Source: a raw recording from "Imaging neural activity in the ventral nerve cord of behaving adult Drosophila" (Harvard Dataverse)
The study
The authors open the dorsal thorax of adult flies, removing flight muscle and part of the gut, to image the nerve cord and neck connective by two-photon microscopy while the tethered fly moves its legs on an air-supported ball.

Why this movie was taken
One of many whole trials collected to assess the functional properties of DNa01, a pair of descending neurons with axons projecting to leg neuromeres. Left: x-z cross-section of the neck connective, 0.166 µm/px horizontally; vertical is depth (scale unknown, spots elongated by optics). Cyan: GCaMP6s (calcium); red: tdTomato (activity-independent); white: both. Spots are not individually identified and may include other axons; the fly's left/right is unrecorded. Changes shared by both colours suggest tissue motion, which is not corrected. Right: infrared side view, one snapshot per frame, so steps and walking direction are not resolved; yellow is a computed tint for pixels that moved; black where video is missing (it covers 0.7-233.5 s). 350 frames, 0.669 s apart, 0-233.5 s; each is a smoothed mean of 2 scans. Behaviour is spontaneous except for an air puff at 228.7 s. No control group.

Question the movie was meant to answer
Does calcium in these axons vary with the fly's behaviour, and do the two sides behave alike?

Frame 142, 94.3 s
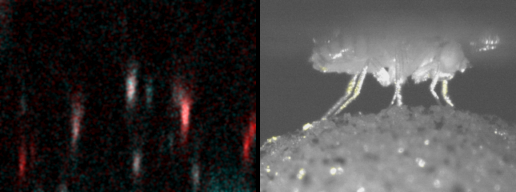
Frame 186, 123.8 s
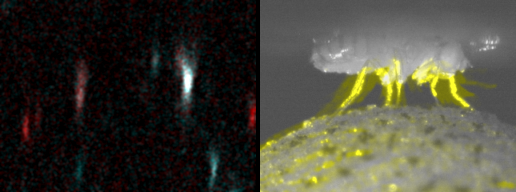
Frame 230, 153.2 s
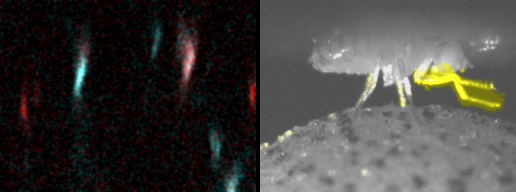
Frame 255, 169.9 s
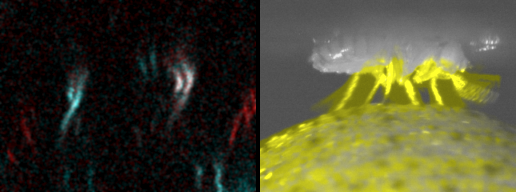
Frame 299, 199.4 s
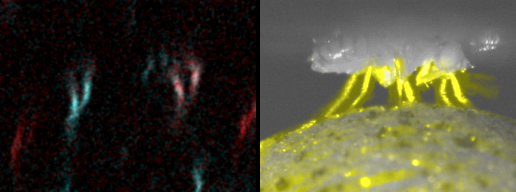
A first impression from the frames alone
One main axon stays low while its partner peaks, then switches on within the same walk. Seen: from about 115 to 128.5 s the ball turns strongly. The counterpart brightens to the top of its GCaMP6s range while the first axon stays tdTomato-dominated. The first axon then becomes GCaMP6s-rich by about 133 s with no stop in walking, and both are high for over 10 s. When the connective splits the profiles, both copies of each axon agree in balance (126.5, 133.1, 146.5 s). A common walking signal, fixed expression or shared displacement cannot easily do this. Known: electrical recordings link DNa01 to steering toward its own side. Inference: separate drive to each side, perhaps set by turning, but the overlap means this is more than simple left-right alternation.

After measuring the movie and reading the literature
One steering axon stays low, then joins partner
During one walk, one of a pair of fly brain-to-nerve-cord axons stayed near its resting calcium level for about 10 seconds while the other was near its maximum, then rose within about 5 seconds so that both were high; the source paper already reports such one-sided activity and links it to turning, which this movie cannot show.

DNa01 is a pair of descending neurons, one per side, carrying brain signals to the leg regions of the fly nerve cord. What decides the reader's interpretation, signed ball rotation, cannot be read from this movie. Unsigned proxies failed, there is no control fly, and nothing was silenced or activated. Turning is inferred throughout.

What is seen is solid. From 119 to 128.6 s the left axon's GCaMP6s/tdTomato ratio is 0.66, close to its resting 0.53, while the right is 1.12, near its top. By 133.1 s the left reaches 2.77; from 133 to 150 s the medians are 2.64 and 0.98. GCaMP6s on the left triples while tdTomato falls slightly, and split copies of the axon agree closely. Averaging two scans cannot make a 10 s state. The ball pauses at 113.7 and 120.4 s, and the left axon was already declining from about 110 s, so the first reader's uninterrupted walk holds only from about 121 s.

At the same criterion there are 4 one-sided walking periods in 2 of 4 flies: one here, three in another fly, none in the other two. Against a simple steering account, all four have the same image side brighter. Both axons fell in 22 of 23 stops and both rose after 22 of 23, across the four flies. A shared walking signal with partly separate drive to each side fits this; in the two flies without such periods the coupling is stronger.

Speed is the main behavioural rival, because ball motion rose at the switch. At matched recent ball motion elsewhere, however, the left was never as low: 0 of 39 frames at or below 0.8. A lasting one-sided state is not needed either: shifting one trace in time gives an equally long run in 53% of shifts here and 44% in the other fly.

The source paper already reports this: modest left-right correlation (r=0.53), both axons linked to forward walking, and one-sided events linked to turning to that side in 4 flies. Later electrical and two-sided calcium recordings agree. Only the description of this episode is left as new.

I judge the dissociation real, partly separate drive well supported for this episode, turning likely but untested, and the finding ordinary. The archived ball-rotation trace for this trial would settle it: yaw one-sided until about 128 s and smaller afterwards would confirm turning; no change in yaw would count against it.

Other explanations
1. Speed: the left axon needs faster walking. For: ball motion 46 to 66 at the switch; correlation of the difference with ball motion in walking 0.27. Against: 39 walking frames elsewhere in the same range of recent ball motion have left median 1.84, and 0 of 39 are at or below 0.8; without the episode the correlation is 0.13. About 8% as sole cause.
2. Carry-over from the preceding decline, or indicator lag. For: left was already falling from 110 s. Against: it then stayed low for about 10 s of mostly moving ball, whereas in 7 of 7 stops in this movie it had risen 5 s later. Explains the start, not the duration; about 5%.
3. Tissue motion or focus. Against: split copies agree closely, tdTomato does not follow. No control fly. About 2%.
4. Clipping or display. Against: left is unclipped when low. Under 2%.
5. A profile is not DNa01, or is mixed with a neighbour. Not excluded by identity; against: symmetric bright pair, both fall in 22 of 23 stops. About 6%.
6. A side-specific difference not tied to turning (expression, damage, surgery, preferred side). For: all 4 periods have the same image side brighter. Against fixed damage: the left reaches its full range in the same walk. About 12%.

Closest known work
Nearest: PMC6197219 (source; passages opened). Same line, preparation and data, same dissociation, already linked to turning. Left as new: only the description of one episode.
PMC12279373 (passages opened): DNa01 recordings predict lower-gain, more sustained steering; an example dual DNa01 recording relates rotation to the right-left difference. The anti-correlation in turns is stated for DNa02, not DNa01. Electrical, not calcium.
PMC12778575 (passages opened): two-sided DNa01 calcium imaging, 10 flies; right-left difference linear with rotational velocity in walking. Averages, not single episodes.
PMC9605690 (passages opened): turn encoding across many descending axons; cites DNa01 asymmetry.

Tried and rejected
Yaw from ball tint (streak orientation, crest-to-lower ratio, left-right balance): unsigned, |r| 0.03-0.10, no turning claim. Threshold, clipping and split profiles: do not explain the effect. Matched ball motion: does not explain it. Test for unusually long one-sided runs: negative in the main movie and fly4. Differences at stops in other movies were excluded by requiring recent walking. In fly4 a red-rich profile overlaps the right axon; it dilutes the right ratio and cannot create the low left one.
Corrected from my first version: that the right axon rose 'at once' (it took about 5 s, 0.45 at 114.4 s to 1.12 at 119.8 s); the claim that both axons share walking modulation was not counted then and is now; turning lowered from 80% to 70%.

